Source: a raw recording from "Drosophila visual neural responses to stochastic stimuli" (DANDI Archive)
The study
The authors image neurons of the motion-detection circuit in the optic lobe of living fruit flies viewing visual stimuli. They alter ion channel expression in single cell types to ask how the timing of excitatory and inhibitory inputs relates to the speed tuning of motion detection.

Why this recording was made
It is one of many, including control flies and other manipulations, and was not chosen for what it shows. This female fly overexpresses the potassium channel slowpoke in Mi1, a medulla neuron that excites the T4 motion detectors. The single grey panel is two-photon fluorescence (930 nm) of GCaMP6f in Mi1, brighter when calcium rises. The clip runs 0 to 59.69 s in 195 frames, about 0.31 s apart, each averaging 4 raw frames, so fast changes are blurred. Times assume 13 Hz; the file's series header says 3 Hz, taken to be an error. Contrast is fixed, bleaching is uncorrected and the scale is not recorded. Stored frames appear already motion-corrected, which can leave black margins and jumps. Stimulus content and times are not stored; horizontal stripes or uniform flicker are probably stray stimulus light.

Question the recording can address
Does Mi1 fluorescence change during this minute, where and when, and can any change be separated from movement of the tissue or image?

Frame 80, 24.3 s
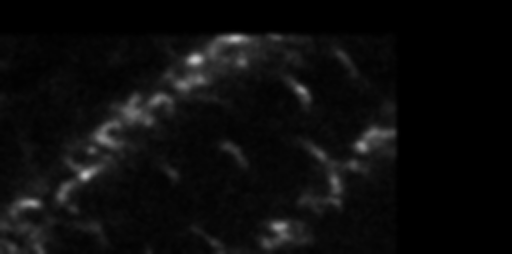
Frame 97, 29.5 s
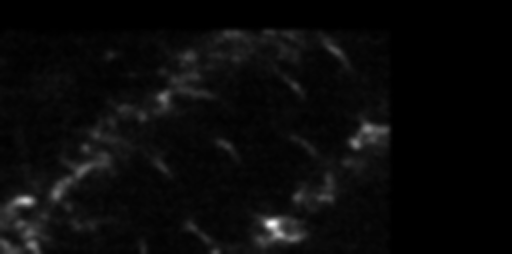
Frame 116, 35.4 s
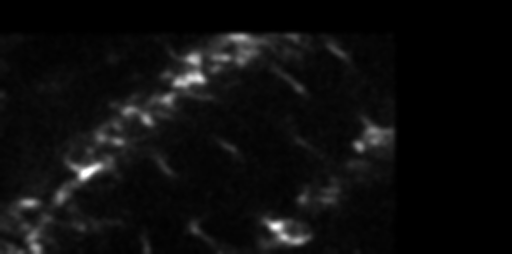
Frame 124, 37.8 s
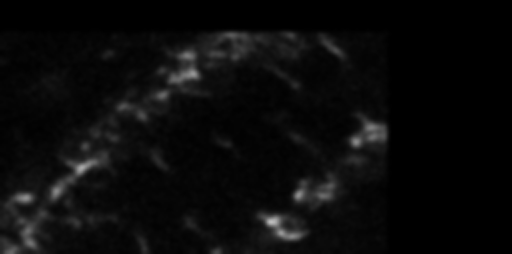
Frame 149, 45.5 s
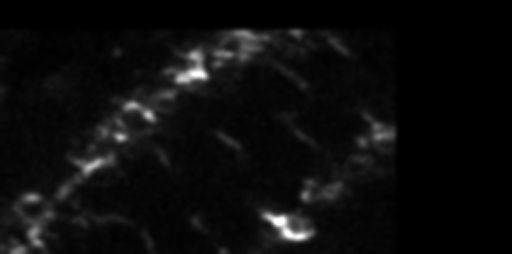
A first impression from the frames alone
Mi1 signal follows an unrecorded stimulus cycle of about 10 s, high in flicker and low in stripes. The stored file has no stimulus record, but faint stray light alternates between flicker and fine stripes about every 5 s. From about 24 s the two-lobed arbor is bright in flicker periods (27.1, 35.4-35.7, 44.3-47.7 and 54.5-57.8 s). It is mostly dim in stripe periods (29.5-32.3, 40.9, 49.2-52.6 and 59.4 s), with a brief exception at 42.5 s. The falls near 48.6 and 58.8 s coincide with the switch while the loop stays bright. Repeated locking to an independent optical timing mark is the strongest evidence here that visual input, rather than depth alone, drives the change. Which visual pattern each period represents is inference.

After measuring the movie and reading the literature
Fly visual neuron brightens whenever the screen flickers
Stray screen light reveals an unrecorded 10-second cycle (about 5 s flickering, 5 s steady), and one region of this fly's Mi1 neurons shows about twice the calcium signal during flicker, as would be expected of a light-driven cell, although small image movements follow the same cycle.

Mi1 carries light-increment signals to the T4 motion detectors. No stimulus record is stored, and no depth record or second channel exists, so visual cause cannot be tested directly. The screen nevertheless leaves a trace. Outside the labelled cells, fine stripes come and go with a 10.0 s period, and when they are weak the background jumps 2.8 times more from frame to frame at almost the same mean. The clip alternates about 5 s of flicker with 5 s of steady light. Naming these the stochastic stimulus and a grey interval is inference.

The first reader's description holds. In flicker the compact spot is brighter than in its neighbouring steady halves in 6 of 6 cycles, the two-lobed arbor in 5 of 6. Late in the clip the differences are 2.67-fold and 1.96-fold. The arbor does not drop promptly at the 38.6 s switch. The effect fills the upper band and is scarce at lower right; an adjacent column lacks it. The loop is nearly flat late but leans the other way across cycles.

Movement is the serious rival. Image position follows the same cycle, and position and shape measures alone account for 70% of arbor variance. After removing them, 1.66-fold (arbor) and 1.80-fold (spot) changes remain; the ten best-matched frame pairs keep only 1.23 and 1.33. Movement therefore probably enlarges the effect without making it, but linear corrections cannot exclude every depth change. Stray light is far too small, and averaging could not make a regional 10 s cycle.

Four of five other movies carry the clock. Of those four, three brighten with flicker: both controls over all bright pixels in 6 of 6 cycles, and one slo fly in a region chosen on separate time. The other slo fly does not, and its bright pixels dim slightly. In the controls the effect survives movement and shape correction, with partial r -0.49 and -0.38 on held-out time. Slowpoke is thus not required; whether it weakens the response is untested.

The '42.5 s exception' belongs to a repeating late rise in the mid band during steady light. No consistent band-wide counterpart appears in other flies, and its cause is unknown.

The source paper could not be opened. Its dataset is named for stochastic stimuli, so such responses are its premise. Mi1 GCaMP6f responses to flashes and noise are published (PMC13211874), as is Mi1 voltage following luminance (PMC8891015). The finding is real, helps recover stimulus timing, and is biologically ordinary.

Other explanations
1. Stimulus-locked movement or focus change, without calcium change (8%). For: right edge about 3 px higher in flicker; proxies explain 70% of arbor variance (may share the stimulus drive); loop and one axon segment weakly antiphase, as tissue shifting in depth would give. Against: effect survives linear proxies (1.66-1.80x) and matched pairs (1.23-1.73x); in the other movies stored-frame edges plus residual shift barely follow the clock (|r| up to 0.14; residual shift alone reaches 0.38 in rec_15982806), yet both controls show the effect. Curved depth effects cannot be excluded by linear regression.
2. Stray light adding to the arbor (<1%). Background means differ by about 9 units against about 1500 in the arbor.
3. Slow spontaneous change matching the clock (<1%). Spot 6 of 6 cycles, 11 of 11 switches; repeats in both controls.
4. Behavioural state locked to flicker modulating Mi1 (about 2%). Behaviour not recorded; regional selectivity argues against a global gain change.

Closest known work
PMC13211874 (passages opened), nearest: Mi1 GCaMP6f under two-photon rises to full-field light onset, decays to a plateau, and gives receptive fields from ternary noise. Same: cell, indicator, flash and noise drive. Differs: C2 silencing, axon terminals, known stimulus; no slo, no stray-light clock. What is left as new: only the recovery of stimulus timing from stray light in these files and the per-recording description.
PMC8891015 (passages opened): Mi1 voltage positively correlated with luminance in 60 Hz binary white noise. Differs: patch clamp, no slo.
PMC8967382 (not opened): lamina contrast and luminance signals upstream of the ON pathway.

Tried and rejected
Light-to-arbor cross-correlation within flicker: dominated by a zero-lag value also present in the loop; 4-frame averaging blurs it. Mean background as clock: too weak. Frozen noise: within-flicker arbor courses do not repeat (r 0.09, null 0.22), while spot and mid band modestly exceed null. Genotype comparison: 3 slo and 2 control flies in different planes, no claim. Registration: first attempt failed on a library argument; the replacement reached its search limit at about 5-8 s, so early frames are less reliable. Could processing create it? Four-frame averaging, smoothing and fixed contrast cannot make a 10 s cycle confined to one region; upstream motion correction could make position follow the cycle and so inflate it; the excerpt holds only six cycles, and traces were rebuilt from 8-bit display values.

